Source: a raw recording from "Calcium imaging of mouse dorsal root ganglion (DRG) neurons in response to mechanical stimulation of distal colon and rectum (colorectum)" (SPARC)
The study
The authors image sensory neurons in ganglia still connected ex vivo to the distal colon and rectum, apply mechanical stimuli (distension, mucosal shear) and then chemicals, and map where responding neurons lie in thoracolumbar and lumbosacral DRGs.

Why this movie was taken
It is one of many routine recordings, not chosen for its content, and may be uneventful. T12 ganglion, male mouse 20200618, 25.8 weeks, saline group. The file name indicates mucosal shear (fluid flow along the colorectal lining); 'Lyr2' may mean a second focal layer, which is not confirmed. VGLUT2 sensory neurons express GCaMP6f (brighter when calcium rises); widefield. Only a small share of a ganglion's neurons serve the colon. Top: fluorescence, reduced in size. Bottom: same field, aligned, each spot's rise over its baseline relative to its surroundings (black none, white 4%), lightly smoothed in space and time; it hides whole-field changes, and focus shifts, movement or debris can light it up. Rings or crescents there when tissue shifts are probably dust. 175 frames, one in 12 of 2100, 0 to about 35 s (timed from this mouse's other recordings); brief events can be missed. Stimulus onset times and scale not recorded.

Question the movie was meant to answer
Do any neurons in this ganglion change calcium during the recording, and if so which, when and for how long?

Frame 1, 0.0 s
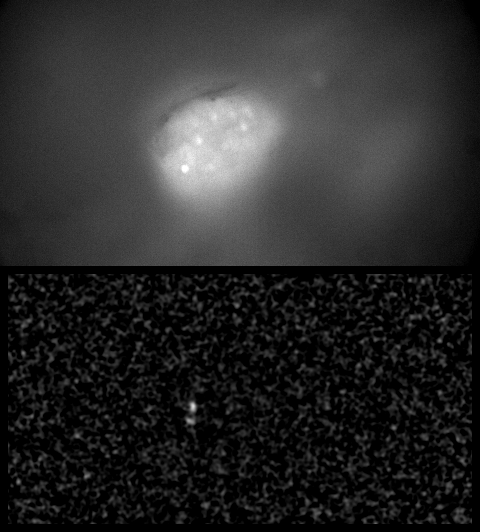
The T12 ganglion holds the cell bodies of sensory neurons whose axons run out to the body and viscera and centrally to the spinal cord; only a small share supply the colorectum. When fluid shear deforms mechanosensitive endings in the mucosa, those endings should fire. Spikes reaching the soma open voltage-gated calcium channels, and GCaMP6f in the VGLUT2 neurons reports the calcium entry as a rise in brightness, with a decay lasting hundreds of milliseconds or more. The recording asks which somata, if any, do this.

At the start, the ganglion is mostly quiet: its packed neurons merge into a diffuse glow, and a few somata stand out, one strikingly bright. That steady brightness may reflect high GCaMP expression, raised resting calcium or shallow depth, so it is not evidence of firing. The exception is a pair of small spots above baseline, beside a moderately bright soma and toward the brightest one. Their centres lie nearly two soma widths apart, so they are more likely two neurons already raised in calcium than two edges of one displaced cell. A focus shift is still possible, and the stimulus timing is unknown; a rise and decay at a fixed place would favour calcium. Elsewhere, the map shows only noise-like speckle.

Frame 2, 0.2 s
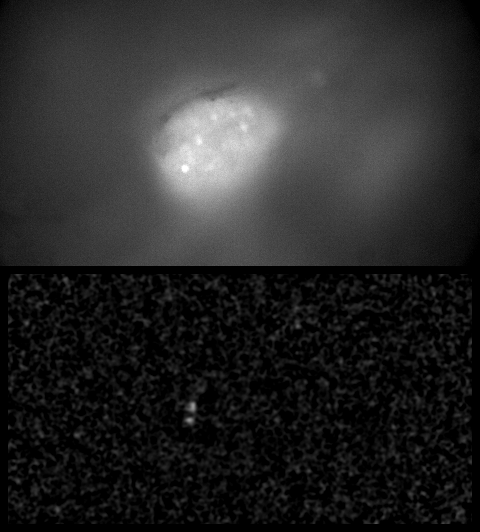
The ganglion remains quiet apart from the same small site beside the moderately bright soma, where the two spots persist above baseline. The upper one is dimmer and broader, while the lower one is about as bright as before. Persistence at one place over 0.2 s argues against random noise, and it would fit one or two neurons whose GCaMP6f signal is already raised and slowly falling as calcium is pumped out and leaves the sensor. But a slight displacement of a soma or its edge would persist too, and temporal smoothing carries signal between frames, so this small dimming is not yet a decay.

No other neuron joins in: the brightest soma shows no rise of its own. The speckle weakens across the whole map, including outside the ganglion, so that change is not neuronal. Nothing yet ties the site to mucosal shear.

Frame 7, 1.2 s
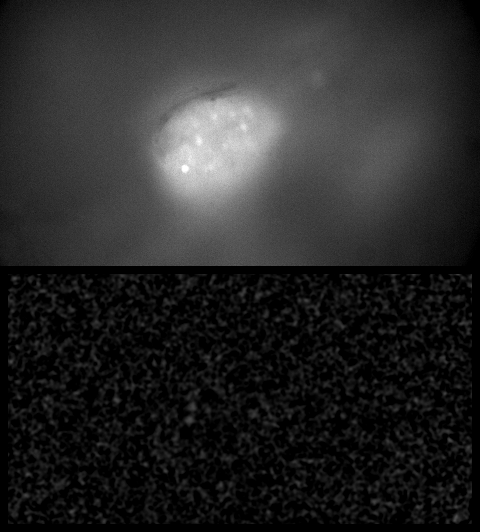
The first site is returning to baseline, and a second neuron probably produces a small, brief calcium transient. The pair of spots beside the moderately bright soma fades over about a second without travelling, until both barely exceed the speckle. That is what one or two neurons would show as pumps and exchangers clear calcium and GCaMP6f releases it. The ganglion makes no measurable sideways movement meanwhile, which favours calcium, though a settling focus is not excluded. A soma-sized patch close by, deeper among the somata, stays below its own baseline.

Meanwhile a compact spot in the opposite half of the ganglion, near its margin, appears at 0.4 s, stays clear from 0.6 to 1.0 s and is falling but still visible at 1.2 s. Its different timing argues against one tissue movement causing both. Its abrupt rise, small size and brevity would suit one or a few spikes, possibly in a deeper or dim soma, since no distinct cell stands out there. Whether it is spontaneous or shear-evoked is unknown.

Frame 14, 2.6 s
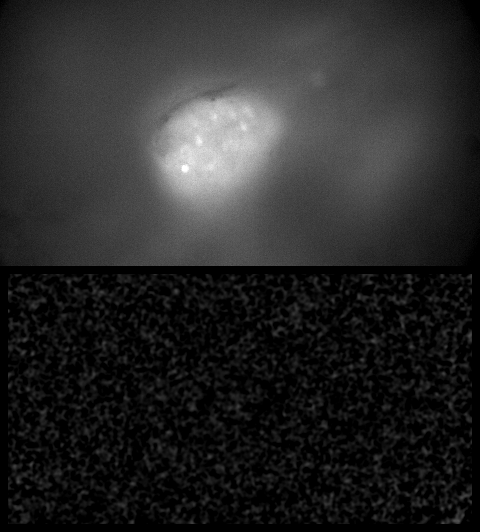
The ganglion settles to an almost uniform baseline, and no neuron shows a new, convincing calcium rise. The pair beside the moderately bright soma lingers weakly and sinks toward the speckle by about 2.6 s, so its visible decline takes roughly two and a half seconds. Slow calcium clearance, perhaps with some continuing low-rate firing, could produce that. Displacement is a poor explanation: the ganglion holds its position, and the dark patch nearby neither fills in as the pair fades nor belongs to the same cell. It is a separate soma-sized site that simply stays below its own baseline. A slow settling of focus at the start of the recording is harder to exclude.

The brief spot near the opposite margin has returned to baseline and does not recur, leaving it so far a single small transient. A faint patch at 2.2 to 2.4 s lies outside the ganglion, where no soma is visible, which cautions against reading similarly weak spots as firing. There is still no sign of a shear response.

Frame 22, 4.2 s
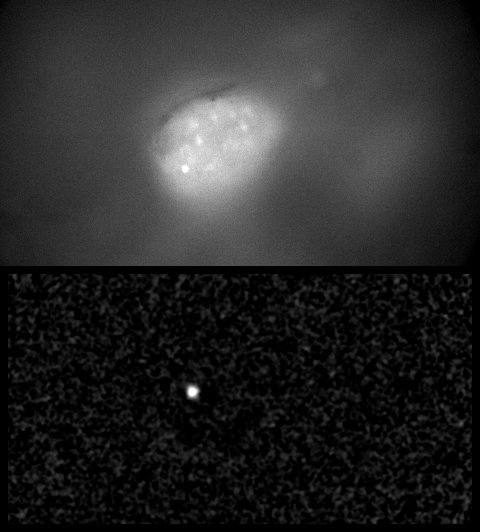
A single neuron now produces the first convincing calcium transient of the recording. Its soma is still at baseline at 3.4 s, shows a faint smudge at 3.6 s, is clearly raised by 4.0 s and reaches at least the 4% ceiling of the map by 4.2 s, so its true peak may be larger. The signal stays fixed, compact and roughly cell-sized, coinciding with a modestly bright soma between the earlier site and the creased margin of the ganglion. A shift would usually light one edge and darken the other, and would affect neighbouring somata; here they stay flat, and the dim surround is probably just local background subtraction.

The rise over a few tenths of a second would suit a short burst of spikes opening voltage-gated calcium channels, with calcium still entering faster than it is cleared. Whether mucosal shear drove it or the neuron fired spontaneously cannot be told without the stimulus time; its decay or any repeat will be informative.

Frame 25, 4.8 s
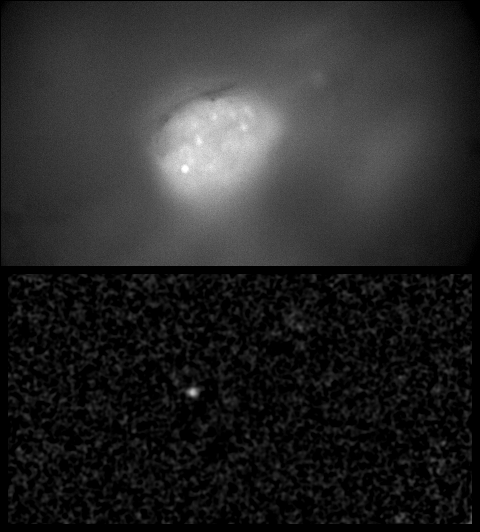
The neuron that fired is now recovering: calcium entry has probably stopped or fallen below the rate of clearance, so pumps, exchangers and internal stores draw calcium down and GCaMP6f releases it. Its soma stays at or above the 4% ceiling through 4.4 s, shrinks slightly but remains strong at 4.6 s, then drops clearly by 4.8 s without returning to baseline. Beneath that ceiling, the unsmoothed fluorescence reaches about 8% over its surroundings at 4.2 to 4.4 s and falls by more than half by 4.8 s, which is quick enough for GCaMP6f after a short burst rather than sustained firing. The signal stays in place and has now lasted about 1.2 s from its first trace. A tiny shift or softening of the tissue alters other somata by only about 1%, so it cannot account for this fall.

No other neuron joins it. The weak, diffuse patch at 4.6 to 4.8 s lies outside the ganglion and is not convincing activity. This isolated response could still be spontaneous or shear-evoked.

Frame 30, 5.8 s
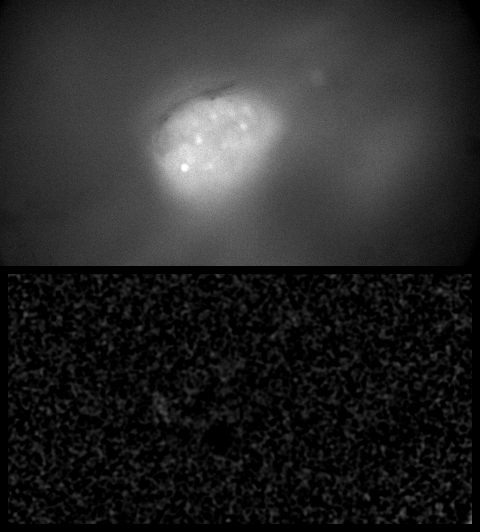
The neuron that fired completes its recovery: its signal, already falling at 4.8 s, is dim by 5.0 s, faint at 5.2 s and lost in the speckle by about 5.4 to 5.6 s. The steady decline at one place shows that the 4.8 s drop was not simply a focus change. It fits calcium clearance and its release from GCaMP6f without renewed entry, so the whole transient lasts roughly 2 s, its tail stretched a little by smoothing. No second rise follows, favouring one brief burst over sustained firing, but this does not separate a spontaneous discharge from a shear response.

No other neuron convincingly joins in. A faint patch appears at 5.8 s along the ganglion's margin near the brightest soma, elongated rather than soma-shaped, while an area deeper inside the ganglion has darkened. The patch is too new and weak to assign: a deeper neuron beginning to gain calcium or a small focus change could each produce it.

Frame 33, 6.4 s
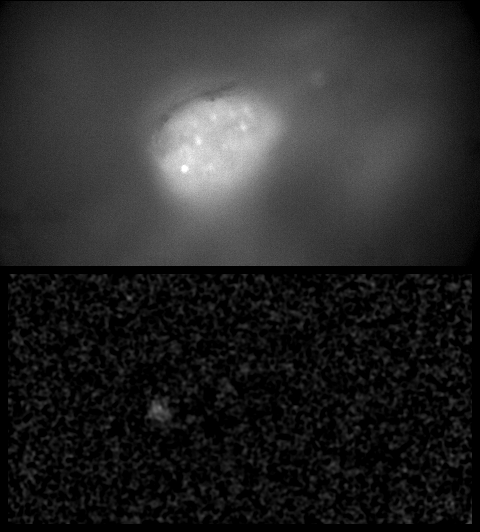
A second site, at the ganglion's margin near the brightest soma, now brightens steadily, and this is probably a neuron with slowly rising calcium. The faint, elongated patch first seen at 5.8 s has stayed in place, becoming stronger and rounder through 6.0 and 6.2 s and brightest at 6.4 s. It remains well below the map's ceiling and spreads wider than the sharply focused somata, as a deeper neuron's scattered GCaMP6f light might. Repetitive, low-rate firing could build calcium gradually like this.

Sideways movement is a weak alternative. The site lies where brightness falls steeply at the ganglion's edge, but the tissue only flickers back and forth by a tiny fraction of a soma width while the signal climbs without following it. A focus change confined to this part of the margin is harder to rule out. A later decay while neighbouring tissue stays steady would favour calcium. The neuron that fired earlier stays at baseline, and a link to shear remains untested.

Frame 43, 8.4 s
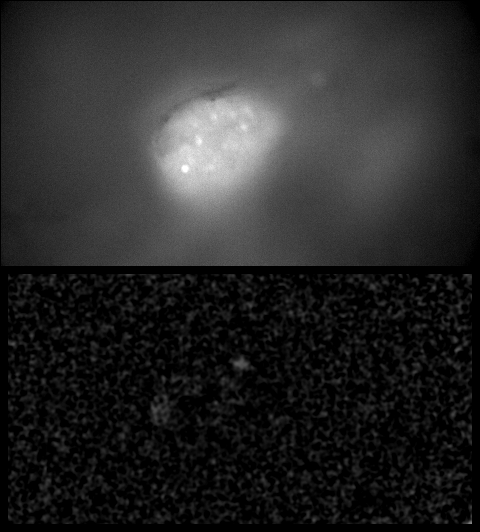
The probable deep neuron at the margin near the brightest soma holds its raised signal, then falls away. It is strongest and most compact at about 6.8 to 7.6 s, weaker at 8.0 s, and only a faint, diffuse patch by 8.4 s. This slow rise, plateau and decline at one place would suit a few seconds of low-rate firing, then calcium clearance. The ganglion holds the same position throughout the fall, so sideways movement does not explain it, and a soma-sized dark patch deeper inside stays below its own baseline through the rise and the fall alike. A local focus change remains possible because no sharp soma marks the site.

About 8.2 to 8.4 s a second small spot appears at the ganglion's upper margin, near the end of the crease. It goes from speckle to clear within about 0.4 s with no matching movement of the tissue, so another neuron firing briefly is the likelier reading. Its decay should help decide. Neither site can yet be tied to shear.

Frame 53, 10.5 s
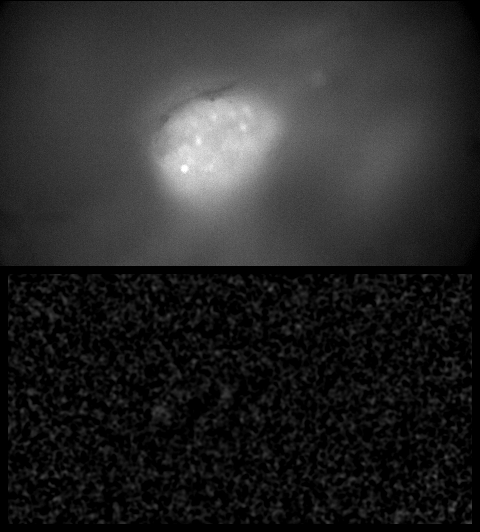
The probable deep neuron at the margin near the brightest soma raises its signal again. It is diffuse at 8.9 s, compact and brightest around 9.5 to 9.9 s, weaker at 10.1 s and faint by 10.5 s. A second rise at the same place, clearly shorter than the first plateau, could be a renewed bout of firing followed by calcium clearance. The tissue sits in the same position at the trough near 8.6 s and at the peak near 9.8 s, so repeated sideways movement does not explain the two humps; a local focus change is not fully excluded.

The spot near the crease peaks by 8.6 s, fades steadily and is lost by about 9.5 s. Its abrupt rise and one-second decay make a small calcium transient in another neuron likely. Meanwhile a tiny spot near the opposite margin appears by 8.9 s, strengthens at 9.1 s and fades through 9.5 s to a trace. It lies within a soma's width of the brief spot near 1 s and has the same fast rise, so one neuron there is probably firing intermittently. These staggered events show no common onset that would suggest a shear response.

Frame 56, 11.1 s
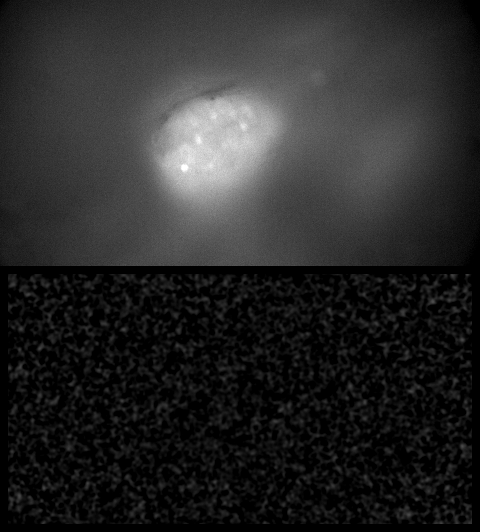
The ganglion returns to a quiet baseline, with no neuron showing a new calcium rise. The probable deep neuron at the margin near the brightest soma loses almost all its remaining signal between 10.5 and 10.9 s. That completes its second episode and fits calcium being cleared after firing has stopped.

A faint patch deeper among the somata fades too, but it was no stronger than the speckle, so it says little about joint settling. The soma-sized dark patch near the middle of the ganglion also begins to fill in, as that site climbs slowly from below its own baseline. The neuron that fired near 4 s remains the most convincing responder and stays silent, as does the site near the opposite margin. There is still no sign of a sustained or repeated response to shear.

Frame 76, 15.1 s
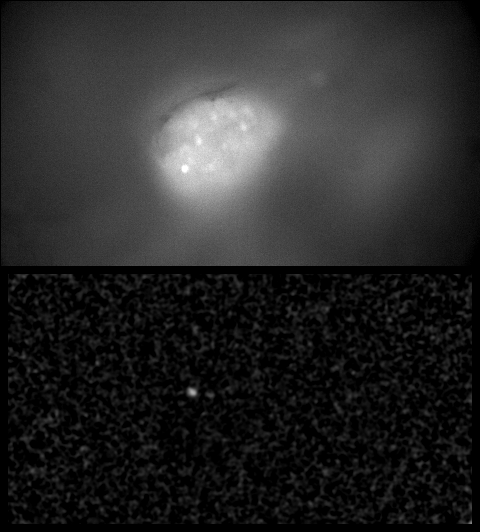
The neuron that fired near 4 s fires again. After about three seconds in which the ganglion shows no clear transient (the neuron is still flat at 13.7 to 13.9 s), a compact, cell-sized calcium rise begins at about 14.1 s. It peaks twice, near 14.3 and 14.9 s, and is still raised at 15.1 s. It coincides with the same modestly bright soma between the first site and the crease. Recurrence at one soma about ten seconds later, with neighbours flat, makes this an active neuron; the rise is far larger than the slight movement of the tissue could produce, and it has no dark partner edge.

Each peak reaches about 4% over the surroundings, half the height of the first transient, so each probably reflects fewer spikes. The dip between them suggests two separate short bouts rather than continued firing. A faint neighbouring spot at 15.1 s, deeper in the ganglion, is the site that was dark earlier, now climbing slowly above its baseline; it is not yet a second responder. Such discrete bouts could be spontaneous or shear-evoked.

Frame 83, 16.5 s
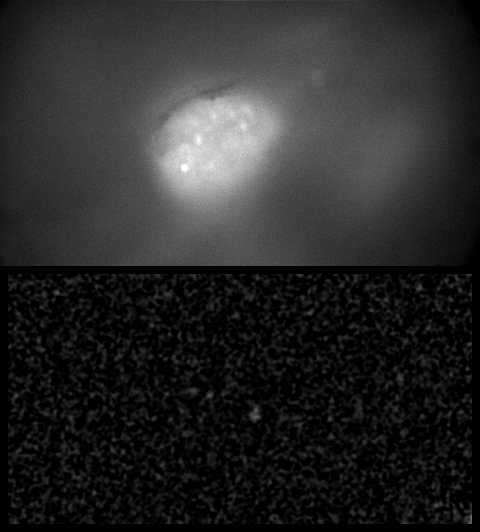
The neuron that fired near 4 s recovers, then fires once more. Its signal falls from 15.1 s almost to baseline by 15.5 s, rises abruptly to another peak at about 15.9 s, and is only a faint smear by 16.5 s. In the unsmoothed fluorescence this peak, nearly 4%, matches the two before it; smoothing makes it look weaker. Brief rises of similar size about 0.6 and 1 s apart suggest short, separate bouts, probably of few spikes, with calcium mostly cleared between them, rather than sustained discharge. In other mouse DRG, GCaMP6f resolves single spikes at such low rates (PMC6513768).

The faint spot deeper in the ganglion persists throughout and slightly outlasts it. That makes noise less likely, but it climbs gradually, without the abrupt rise of a burst.

A third site, near the opposite margin, jumps above the speckle by 16.3 s and is still raised at 16.5 s. It lies at the same soma-sized spot as the brief rises near 1 and 9 s, with the same fast onset, so one intermittently active neuron there is now likely. Staggered onsets give no sign of a common shear response.

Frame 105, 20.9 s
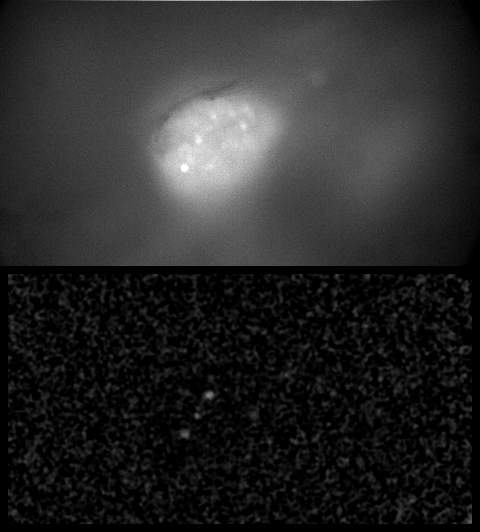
The neuron near the opposite margin fires again. Its calcium signal from 16.3 to 16.5 s has faded to a trace by 17.3 s and is still low at 18.7 s. It returns compact and clear at 19.3 to 19.5 s, weakens by 20.1 s and is only a trace by 20.9 s. Four brief rises at one soma-sized place, each with a fast onset and a decay of a second or two, make this an intermittently active neuron with short bouts. The neuron that fired near 4 s stays at baseline.

Two other sites behave differently. The faint spot deeper among the somata never fully fades and strengthens slowly to 20.9 s, while the brightest soma shows a rise from 17.9 s that also grows. A small spot joins them beside the moderately bright soma by 20.9 s. A gradual focus or tissue drift could explain the brightest soma, where slight sharpening adds much light. It explains the deeper site less well: that soma has gained about 3% since the start, while other visible somata have not brightened. Slowly building resting calcium or sustained low-rate firing is possible there. A shear response remains unproven.

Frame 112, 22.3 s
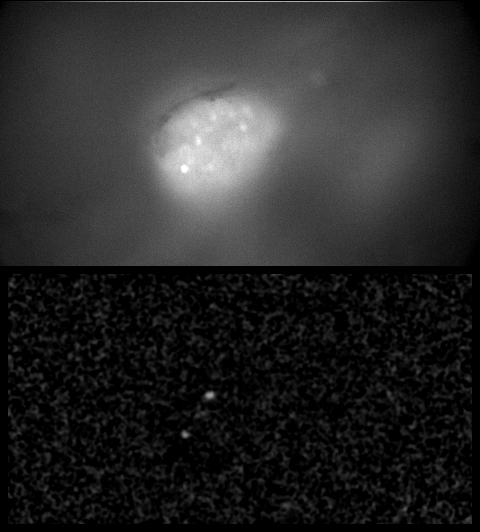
The ganglion gains no new responder, but the site deeper among the somata keeps climbing, becoming rounder and more compact by 22.3 s. Its whole soma has been brightening smoothly, from below its own baseline early on, with no abrupt onset and no decay. Spikes in the neuron that fired near 4 s gave sharp rises that cleared within a second or two, so this is not one burst. If it is calcium, a slowly rising resting level or sustained low-rate firing would be needed. A slow local focus change would also give a smooth climb, but comparable somata have not followed it.

The signal over the brightest soma grows only slightly and unsteadily. It narrows from a broad patch to a small spot, and a small focus or position change probably accounts for at least part of it. The spot beside the moderately bright soma loosens into a faint smear between them, which also suits drift more than a discrete transient.

The intermittent neuron near the opposite margin returns to baseline, and the one that fired near 4 s stays silent. Nothing here identifies a shear response.

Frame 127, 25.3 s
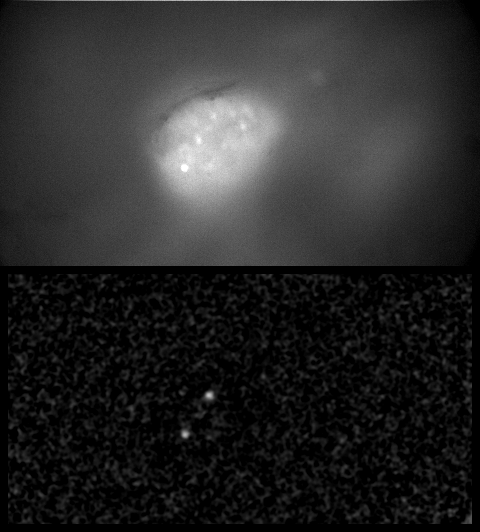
The ganglion still has no new responder, and the two slow sites remain raised. The site deeper among the somata stays fairly steady to about 24.5 s and ends slightly stronger and rounder, now about ten seconds after it first stood out. The brightest soma's signal wavers without a clear dip until about 24.3 s, then strengthens by 24.9 s and is stronger and rounder at 25.3 s.

Neither site shows a sharp onset or a decay to baseline. If this is calcium, sustained low-rate firing or a raised resting level must keep it up about as fast as pumps remove it. Both sites strengthen together at the end, and a weak smear persists beside the moderately bright soma, which leaves a slow focus or tissue drift possible, especially at the brightest soma, where a small sharpening adds much light. The deeper site has gained over 4% since the start while other visible somata have stayed within about 1%, so one shared drift explains it less well, but this does not prove firing.

The neuron that fired near 4 s and the intermittent one near the opposite margin show no clear rise, so a shear response remains unidentified.

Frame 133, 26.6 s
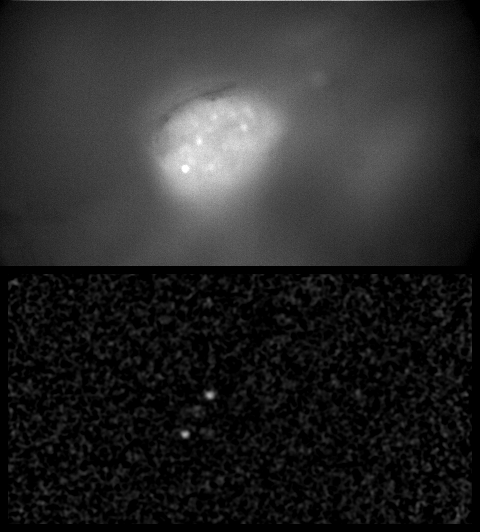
The ganglion stays in the same state, with no neuron starting or ending a clear calcium transient. The site deeper among the somata keeps an almost constant signal, now more than eleven seconds after its first trace. If that is calcium, regular low-rate firing or a raised resting level must be balancing clearance.

The brightest soma instead dips slightly around 25.7 to 25.9 s and recovers by 26.1 to 26.6 s. By 26.6 s, faint smears accompany it at two other visible somata, the moderately bright one and a dim neighbour. Weak, simultaneous gains at cells that already stand out, with the somata looking slightly crisper and displaced, are better explained by a small focus or tissue shift than by several neurons firing together. The deeper site did not follow the brightest soma's dip, so it remains the better candidate for real activity, though slow drift is not excluded.

The neuron that fired near 4 s and the intermittent one stay quiet, and nothing marks a shear response.

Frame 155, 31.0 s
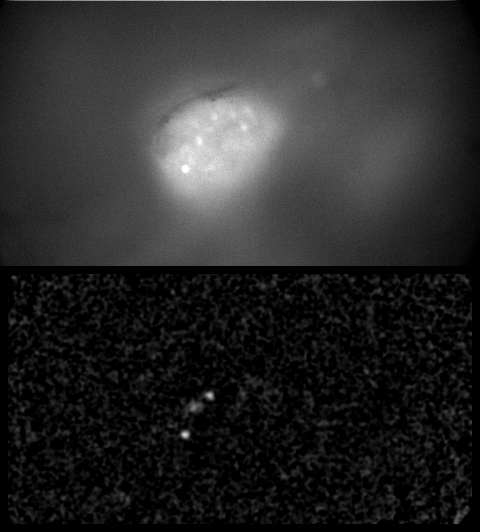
The intermittent neuron near the opposite margin fires again: its calcium signal, flat at 26.6 s, jumps at about 26.9 s, peaks by 27.0 to 27.2 s and fades over the next one and a half to two seconds. This is its fifth such rise at the same soma-sized place, with the same abrupt onset and slower decay. The bouts come several seconds apart at irregular intervals, as ongoing low-rate activity would.

The two long-lived sites stay raised, while a third signal grows beside the moderately bright soma. The smear there is weak from 27.4 to 30.2 s, then is clearly stronger and broader by 31.0 s, where the recording's first signal also lay. The ganglion holds its position while it grows, so a renewed calcium rise is plausible, though the patch sits toward one flank of the soma and is still diffuse. The smear at the dim neighbour fades meanwhile, while another bright soma gains slightly, which keeps a slow focus drift in play for the weaker signals.

The site deeper among the somata has now lasted about sixteen seconds and has stopped climbing. A raised resting level or very steady firing could hold it there. The neuron that fired near 4 s shows no transient, and no shear response emerges.

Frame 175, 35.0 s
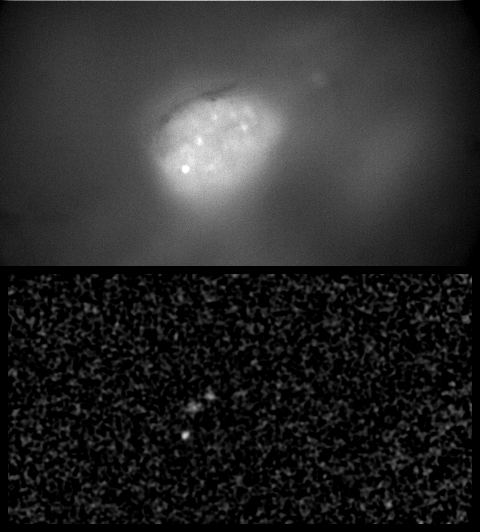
A neuron beside the moderately bright soma produces a clear calcium transient late in the recording, the second strongest in the movie. Its signal dips slightly at 31.6 to 31.8 s, climbs steeply through 32.4 s, is compact and strongest at about 33.0 to 33.2 s, then falls through 34.4 s to a fainter patch at 35.0 s that has not yet reached baseline. A rise of about 5% over one second, with a decay over two or more, would suit a bout of firing lasting a second or so, followed by calcium clearance. The ganglion holds its position throughout, and the slight movements seen earlier could alter this spot by less than 1%. The brightest soma dips and recovers on a different schedule, and the deeper site barely changes, so a shared focus shift explains it poorly. The signal is round, soma-sized and centred on one flank of the moderately bright soma, probably a dim neuron lying against it.

The brightest soma remains raised, while the deeper site weakens only at the end. The stronger speckle at 35.0 s extends outside the ganglion and is not neuronal.

Overall, the neuron that fired near 4 s, this one and the intermittent neuron near the opposite margin are the clearest active cells; the other sites are less certain. Their staggered timing, without a known stimulus onset, identifies no shear response.

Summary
Sensory neurons in this T12 ganglion carry signals from body and viscera to the spinal cord. Spikes reaching a soma open calcium channels, and GCaMP6f brightens until pumps and exchangers clear the calcium. Most of the ganglion stayed at baseline. A pair of spots beside a moderately bright soma faded over the first 2 to 3 s. One neuron then produced a strong transient, rising from about 3.5 s to some 8% at 4.4 s and ending near 5.5 s. It fired again, with three rises of about 4% at 14.3, 14.9 and 15.9 s. A neuron near the opposite margin fired five brief times, near 0.6, 9, 16.4, 19.5 and 27 s. A broad margin site rose twice between about 6 and 11 s, and a spot near the crease once, at 8.4 to 9.5 s. A site deeper among the somata climbed slowly, stood out from about 15 s and stayed raised to the end, as did the brightest soma from about 18 s. The upper spot of the first pair rose again to about 5% near 33 s and had not recovered by 35 s.

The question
The movie answers this largely. One neuron, between the moderately bright soma and the creased margin, changed calcium for about 2 s from 3.6 s (peak at 4.2 to 4.4 s) and again from 14.1 to about 16.3 s. A second, near the opposite margin, fired five times for 1 to 2 s each (19.5 and 27.0 s show it well). A third, against the moderately bright soma, rose from about 30.6 s with its main peak at 33.0 s. Lateral movement of the tissue is far too small to produce these. The crease spot is a likely fourth. The broad margin site is probably a deep neuron, but a local focus change is possible. The deeper slow site gained more than 4% while other visible somata stayed within about 1%, so drift explains it poorly, but nothing shows that it was firing. The brightest soma's small rise may be focus or position drift. Brief events between sampled frames may be missing. Without stimulus timing, none can be assigned to mucosal shear or to a colorectal neuron.

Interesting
1. The neuron near the opposite margin is probably spontaneously active. Its place is also active, with brief rises every few seconds, in this ganglion's other shear recording and in both recordings labelled as probable distension, so the bouts do not depend on one stimulus. I am confident that it is active and moderately confident that it is spontaneous. Recording without any stimulus, then blocking its peripheral nerve, would show whether the spikes start in the endings or near the soma; lidocaine on the nerve has separated these in other DRG (PMC11017743).

2. The clearest neuron fired strongly once, then three times at half the size about 10 to 12 s later. This could be ongoing discharge, or an afferent adapting to repeated stimulation. I am confident of all the events, but not of their cause. Aligning the full-rate trace with flow onset, then blocking the splanchnic nerve, would test whether they come from the gut.

3. The neuron that rose near 33 s may be a colorectal afferent. In the probable distension recording of the same focal layer, the same spot stayed raised for about 5 s. Mouse afferents that respond to both shear and distension exist in lumbosacral DRG (PMC6513768). Confidence is low to moderate, because the stimulus timing is unknown in both recordings; repeating both stimuli with logged onsets would settle it.

